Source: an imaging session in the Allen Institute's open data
# A motor cortex neuron that earns water and then holds up the next trial

One neuron in the motor cortex of this mouse was put in control of a water spout. When it fired, the spout came closer. The cell was almost silent at rest and became one of the two busiest recorded during the task, which looks like successful conditioning. But about 87% of its firing came after the water had been won. It typically gave a modest burst that brought the spout in, eased off while the mouse drank, and then climbed more than twice as high at about the time licking stopped. That second burst earned nothing. Because the next trial could not begin until the cell was quiet, it kept the mouse waiting.

Performance did not improve over the session, yet the recorded cells grew about twice as active. Most strikingly, a neighbour with no influence on the spout switched on in the fifth minute and went on to fire most in the pauses that the conditioned neuron created.

## The circuit and the task

Layer 2/3 of primary motor cortex is a network of interconnected excitatory neurons that combines sensory and frontal input and drives the deeper output layers. A brain–computer interface lets the experimenter decide which of these cells matters for reward. In published work with this task, mice raised the chosen cell's activity about 2.2-fold within 40 trials and succeeded more often, while most surrounding cells changed little (Daie and colleagues, 2026, bioRxiv preprint).

Here a head-fixed, four-month-old female expressed the calcium indicator GCaMP6s in excitatory neurons. Nineteen distinct, hand-picked cells, 125 µm below the surface, were imaged about 19 times a second through five minutes of rest and 18 minutes of task. "Neighbours" share a field 0.8 mm wide and need not be adjacent. Her previous training is not known, and licking was the only behaviour available.

Each trial began with the spout withdrawing and a tone sounding. The conditioned neuron then had 10 s to bring the spout 6 mm closer, in nine steps, with brighter fluorescence producing faster steps. A lick released the water. After a reward the cell had to fall quiet before the next trial; after a miss the next followed in about 1.5 s. The mouse succeeded on 49 of 73 trials.

Activity is given as ΔF/F, the rise in fluorescence over a cell's quiet level, so that 1 means a doubling. It includes some glow from surrounding tissue. A cell counts as "active" above 0.75. "Firing" is an estimate from fluorescence that discounts the indicator's slow decay. All numbers come from this one session unless another study is named.

## 1. The conditioned neuron bursts twice, and the larger burst comes as drinking ends

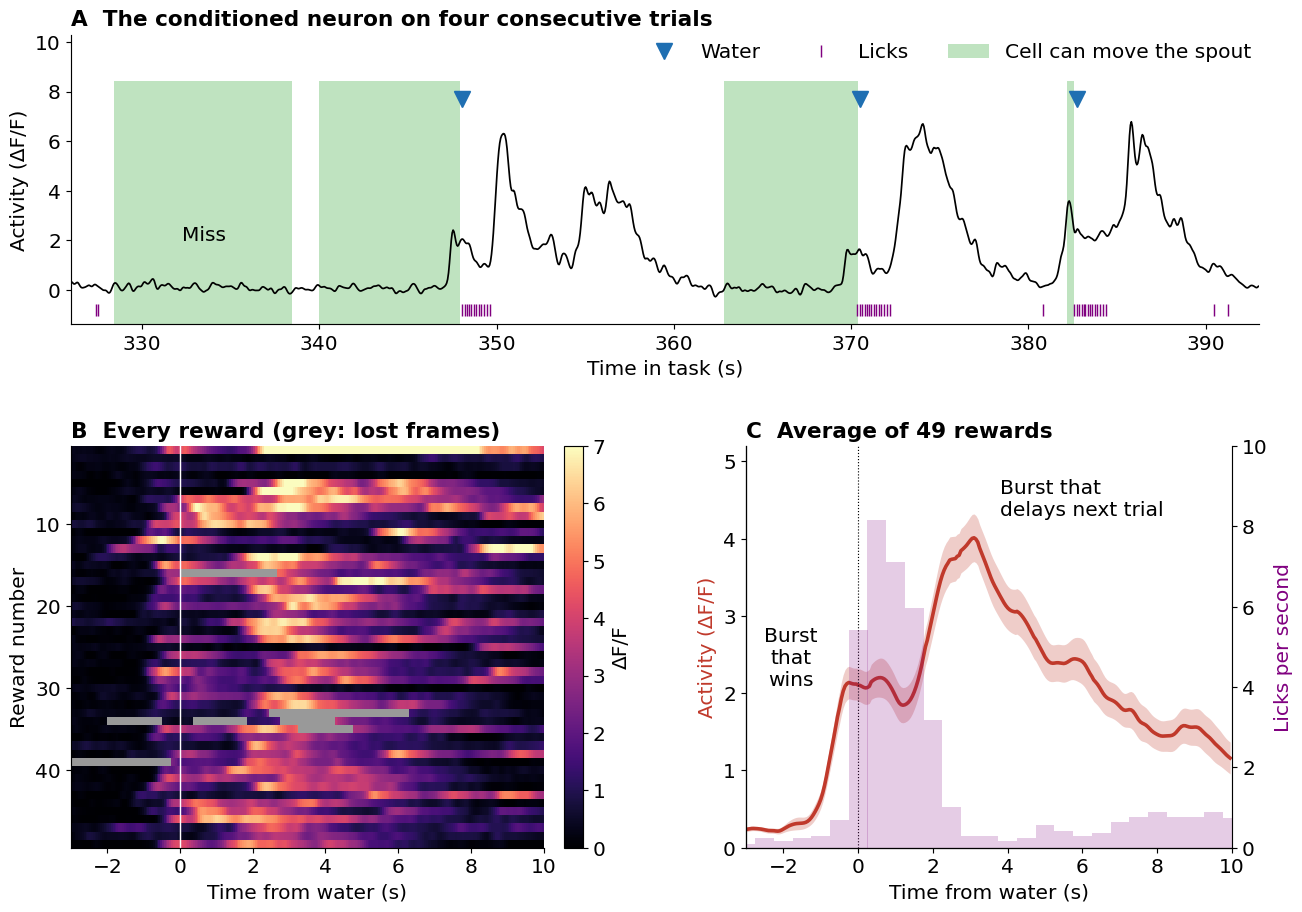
The conditioned neuron was active for 3% of the rest period and 43% of the task. On a typical successful trial it lay quiet for seconds and then rose abruptly, about 0.6 s before the water. On average, 72% of the spout's steps came in the last second of its approach. This first burst reached a median of 2.4 ΔF/F.

The mouse then licked for about 2 s, at nearly seven licks a second. The cell's firing dipped about a second into drinking and surged again. The second burst rose most steeply 2.1 s after the water, a median of 0.25 s after the last lick, and reached a median of 5.7 ΔF/F. It peaked higher than the first on 37 of the 44 rewards recorded without a gap. It rode on leftover fluorescence, however, and its own rise was about 3.7. Further bursts often followed.

The intervals between water and the next trial took up 56% of the task and held 87% of the cell's firing. The periods when it could move the spout took up 39% and held 10%. The rules exaggerate this contrast, since a burst ends the trial and further firing prolongs the interval. They do not explain why fluorescence climbs again two seconds after the water.

Nor is the second burst an echo of the first. Their sizes were only weakly related (rank correlation 0.24, not significant). On ten rewards the spout crept in with no real first burst, and seven of these were still followed by a large second one. Stray unrewarded licking brought no significant extra firing, but such bouts were typically two licks long, against 15 for a drink.

The cell may belong to a circuit engaged by finishing a drink. My guess is a movement such as swallowing, working the jaw or resettling the forepaws. Neurons that signal the end of a licking bout are known in the cerebellum (Gaffield and colleagues, 2022, eLife). The link here is loose, however. The burst was timed no more tightly to the last lick than to the water, so a delayed response to the water itself fits equally well.

## 2. The second burst costs time, and the mouse never sheds the cost

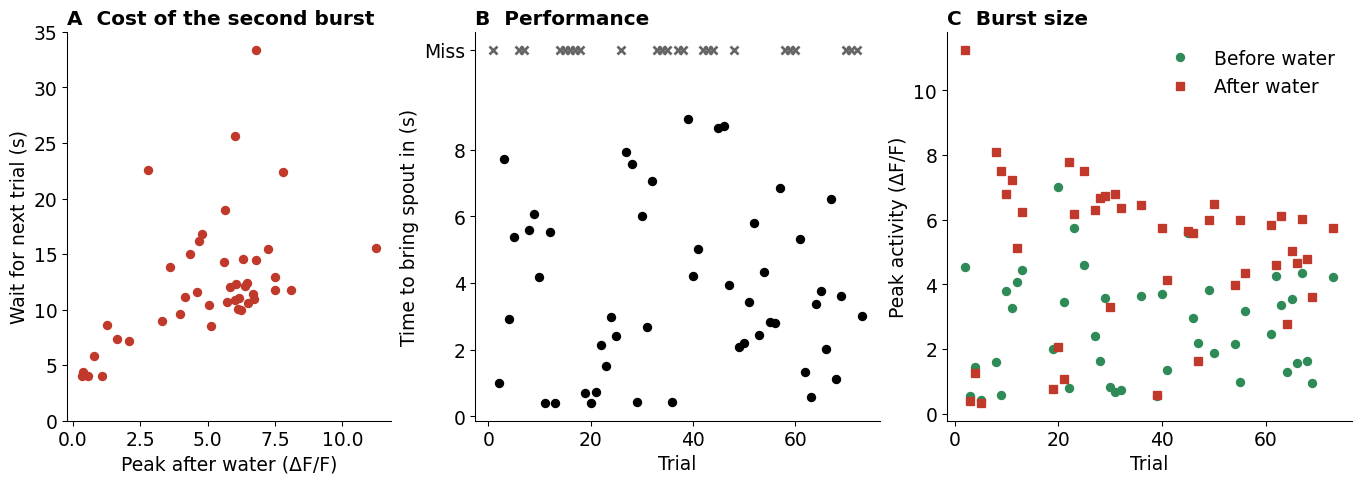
When the cell stayed quiet after water, the next trial could start in 4 s. The seven rewards with little or no second burst were followed by a median wait of 4.3 s. The others were followed by a median wait of 12.1 s, and the longest was 33 s. Waiting beyond the minimum added up to 6.7 minutes, more than a third of the task. Some of this delay belongs to the indicator, whose glow outlasts the spikes, but the repeated fresh rises show that the cell kept firing.

Daie and colleagues also saw activity after reward lengthen the intervals, and described it as activity lingering from the end of the trial. In this cell it is a separate and larger event. It was also there from the start: the cell's largest burst of the session, 11 ΔF/F, followed the very first reward. It therefore cannot have been built up by that day's training.

The second burst did shrink, from a median of 6.4 in the first half to 5.0 in the second. The decline was clear among trials that had such a burst (rank correlation −0.61), though not across all rewards. Pyramidal neurons in motor cortex habituate to reward over days (Lee and colleagues, 2022, eLife), but slow fading of the optical signal could contribute here. Either way, the waits grew no shorter. A plausible reason is that water arrives within a second of the useful burst, whereas the penalty for the second is only an unsignalled delay.

## 3. The winning burst is commoner than at rest but does not grow

While the spout could be moved, the cell began 4.0 bursts a minute, against 1.0 at rest (p = 0.002, although rest supplied only five bursts). The excess came mainly on trials following a reward (5.5 a minute, against 2.2 after a miss). These bursts began anywhere from 0.7 to 8 s after the tone, and 18 of 28 began when the spout had made two steps or fewer. On another 12 trials the cell was already elevated as the tone sounded. Five of those bursts began just as the spout withdrew, so the trial's start may sometimes trigger one.

The usual signs of learning were absent. The mouse won 24 of the first 36 trials and 25 of the last 37. The median time to bring the spout in was 2.8 s and then 3.6 s, an insignificant difference. The winning burst measured 2.4 and then 2.5 ΔF/F. Bursts that began after the tone rose from 2.7 to 5.3 a minute (p = 0.09), but counting those that began just before it, about 20 trials in each half had one.

Bursts were not the only way to win. The threshold for moving the spout lay close enough to baseline that weak activity and measurement noise produced occasional steps. Even missed trials gained a median of four of the nine steps needed, and nearly a quarter of the rewards came by creeping alone. Such rewards would give the circuit a muddled teaching signal. My guess is that the mouse drew on an action she already had, which happened to recruit this cell, and gained enough water without refining it.

## 4. Failures come in runs, while the start signal still gets through

Success followed success 81% of the time, but followed failure only 42% of the time. Misses came in runs of up to five, far more clustered than in shuffled trial orders (p < 0.001). The experimenter briefly raised the threshold early on, which may account for two of the 24 misses.

The cortex had not stopped registering the trials. Two other neurons, here called start cells, rose by about 0.4 ΔF/F within half a second of trial onset. Neither responded significantly less on misses than on successes. The activity of the 18 unconditioned cells just before the tone also failed to predict the outcome of held-out trials.

The conditioned neuron itself carried a trace of the previous trial. Just before the tone it sat at 0.20 ΔF/F after a success and 0.01 after a miss, partly by construction, since a miss means it has been quiet. Yet this residue of calcium or weak firing seems to matter. Trials without a burst were won about half the time after a reward, but only once in 16 after a miss. This suggests a loop through the interface, in which water excites the cell and the residue makes the next water easier to get. Slow swings in motivation would also produce runs, and this session cannot separate the two.

## 5. Drinking excites a few cells and quiets half of them

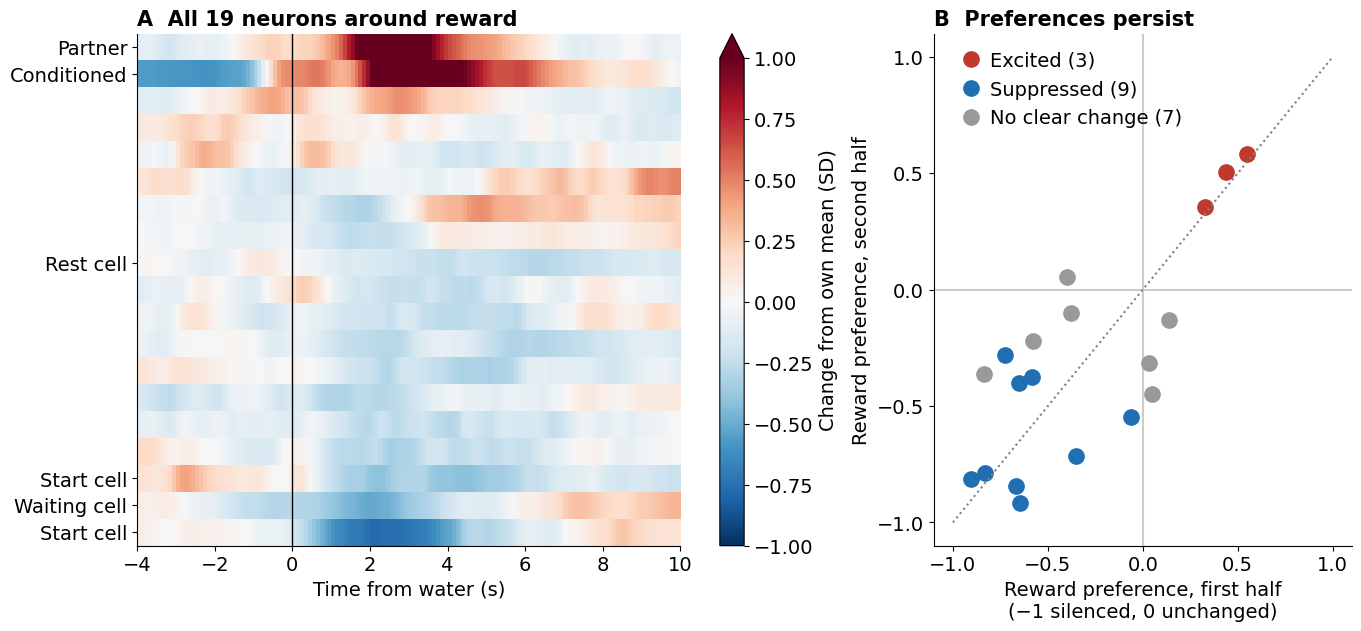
In the three seconds after water, three of the 19 neurons were excited and nine were suppressed, judged against the same activity shifted in time. The 18 unconditioned cells dropped from 3.6 to 2.3 calcium transients per cell per minute, or from 3.7 to 1.3 leaving out the two excited ones. The start cells fell to a fifth or less of their average firing. This is a loss of large, distinct events, which a dimming of background fluorescence would not produce. The brain shifted sideways no more during drinking than at other times.

One neuron acted as a partner to the conditioned cell. Its firing rose 3.7-fold after water, it climbed fastest around the last lick, and it peaked half a second ahead of the conditioned neuron. Their correlation was 0.38 in the task and 0.23 at rest, where it depended largely on one shared burst. The partner rose only slightly with the winning burst, by about 0.1 ΔF/F. So the late burst is shared with at least one neighbour, while the early one is more private, as expected of the signal that defines success.

These preferences were stable. Across cells, the response to reward in the first half predicted that in the second (correlation 0.75).

The conditioned neuron is unlikely to be what silences its neighbours. On six of the seven rewards without a second burst, they were still quieter than average. More probably, drinking interrupts the other movements these cells accompany, or recruits local inhibition from a common source.

## 6. A waiting cell appears in the fifth minute

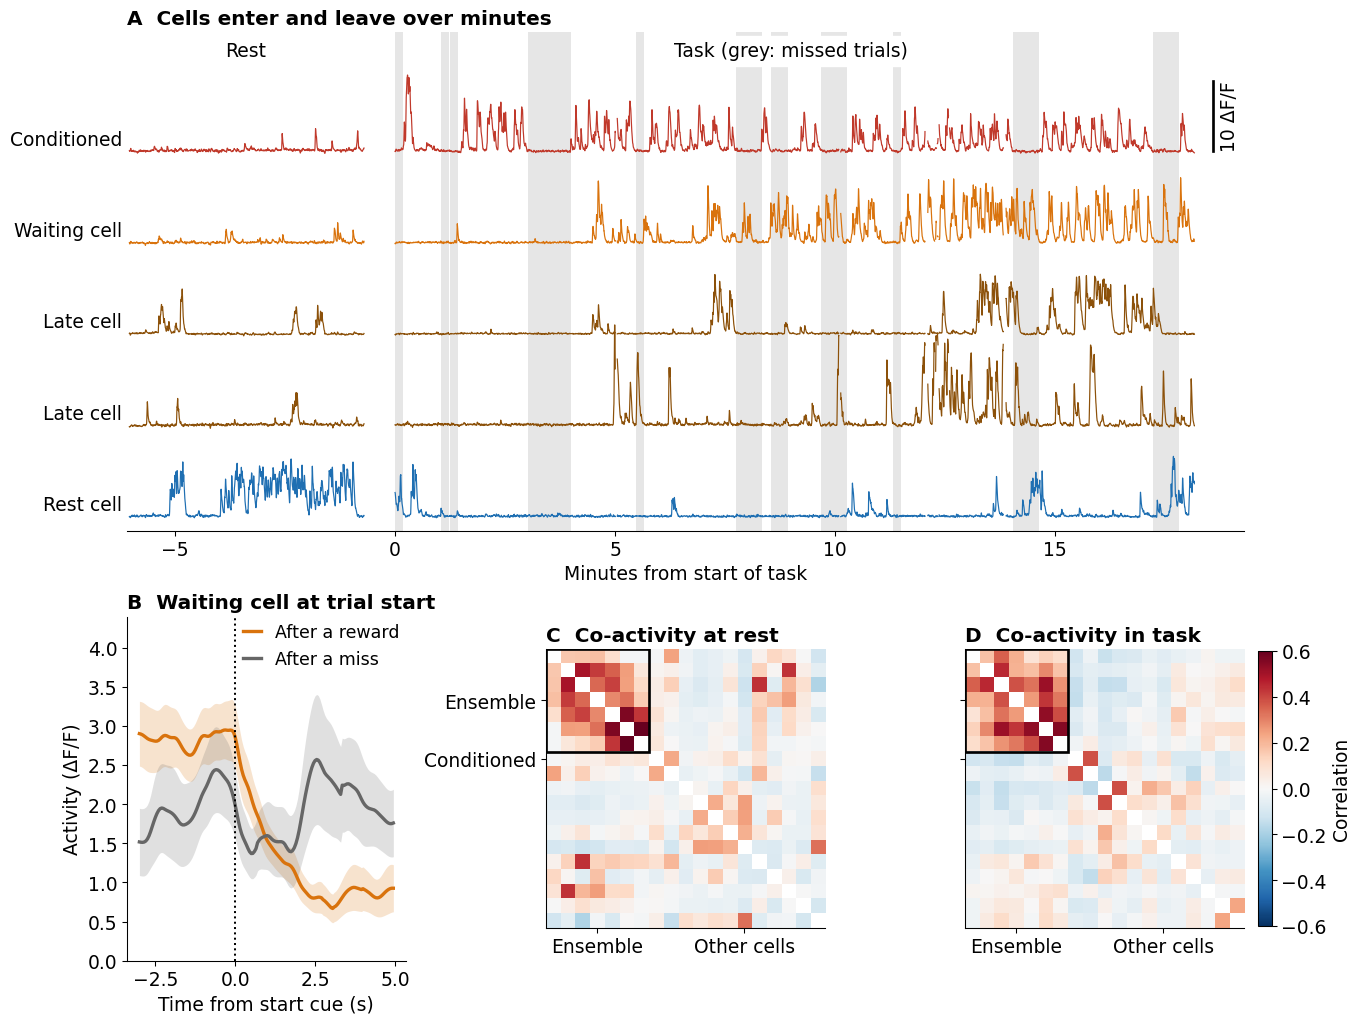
The largest change during the task occurred in a cell with no control over reward. It was active for 5% of rest and under 1% of the first four and a half minutes of the task. It then switched on, and in the second half it was active 64% of the time, with transients approaching 10 ΔF/F.

It began about 8 s after a reward. That wait went on to be the longest so far, but its length cannot have been the trigger, since eight earlier waits had already lasted more than 8 s. A second cell, until then silent in the task, began within about a second of it, and a third followed half a minute later. Those two were active for roughly a third of the second half. Both had fired occasionally at rest, so their arrival may partly be a release from suppression.

Once recruited, the waiting cell followed the trial cycle. It was quietest during drinking and fired most 5 to 10 s after the water. When the spout withdrew and the next tone sounded, its firing fell by 78%, and a fall occurred on 33 of 35 occasions. The drop was just as clear when the next reward was still more than 3 s away. After a miss, when the spout had less far to withdraw, the dip was only brief. During missed trials the cell fired at two-thirds of its waiting rate, so "waiting" describes its preference only roughly.

A cell drifting into focus is an unlikely explanation. A rough estimate of focal depth changed by less than 1 µm across the switch. The cell's baseline brightness rose only 13% over the task, and the conditioned neuron's baseline stayed level.

Its timing resembles preparatory activity, which builds before a trial and ends when the trial starts. Daie and colleagues found that learning-related changes in connectivity were concentrated in neurons active before trial onset. This cell could be one of that kind being recruited. But performance did not benefit, and three cells starting so close together suggests a shared change of input. A new posture or habit adopted during the pauses is at least as likely.

## 7. A seven-cell ensemble predates the task and tracks brain movement

Most pairs of neurons were uncorrelated, but seven fired together. Their average pairwise correlation in the task was 0.30, against 0.00 for all other pairs. At least five of the seven were active at once in 20 episodes, covering 2.4% of the task, where independent cells would manage about 0.02%. The same seven, picked out from the task alone, were almost as tightly coupled during the earlier rest (0.27).

The task did not create the group, but it did modulate it. The ensemble, which includes one start cell, nearly doubled its firing at trial onset and fell to 44% of its average during drinking. It showed no sign of helping to win water, being equally active during successful and failed attempts and slightly anticorrelated with the conditioned neuron (−0.10). It did track small sideways shifts of the brain (0.31, higher than for any time-shifted comparison). The shifts were mostly under 2 µm, and the transients were large and decayed like calcium signals, so they are unlikely to be motion artefacts.

These cells probably accompany body movements that also jostle the brain, bound together by common input or mutual connections. If so, the mouse was not driving the spout by general struggling.

## 8. Activity doubles during the task while the active cells change

At a typical moment in the task, three of the 19 neurons were active. The median cell was active 12% of the time, with a range of 2% to 43%, and produced 3.3 transients a minute. Among 1,228 transients, the median rose by 1.7 ΔF/F and lasted 1.4 s at half height. The largest tenth rose by 5.8 or more and supplied 30% of the summed amplitude. Events of this size are probably bursts of many spikes. Since the cells were hand-picked, the layer as a whole is likely to be sparser.

The average cell was active 14% of the time at rest and 16% in the task, but that similarity hides a steady climb, from 9% in the task's first quarter to 21% in its last. The three late-starting cells supplied about two-thirds of the rise, and the typical cell's baseline brightness stayed level.

How busy a cell was at rest said little about how busy it would be later (rank correlation 0.28, not significant). The clearest case was the mirror image of the conditioned neuron. This rest cell fired for minutes on end before the task, active 64% of the time, and then fell to about 12%. It came back during the last two runs of misses, although it was not reliably tied to misses across the session.

Changes of behavioural state are known to raise firing in some motor cortex neurons and lower it in others, with noradrenaline involved in the deep layers (Schiemann and colleagues, 2015, Cell Reports). Something similar may have occurred here, although the ranking changed just as much between the task's first and last quarters (0.11). A large rise from rest to task is therefore weak evidence of conditioning. The conditioned neuron's fourteen-fold increase in active time came mostly after reward, and a neighbour that controlled nothing ended the session busier still.

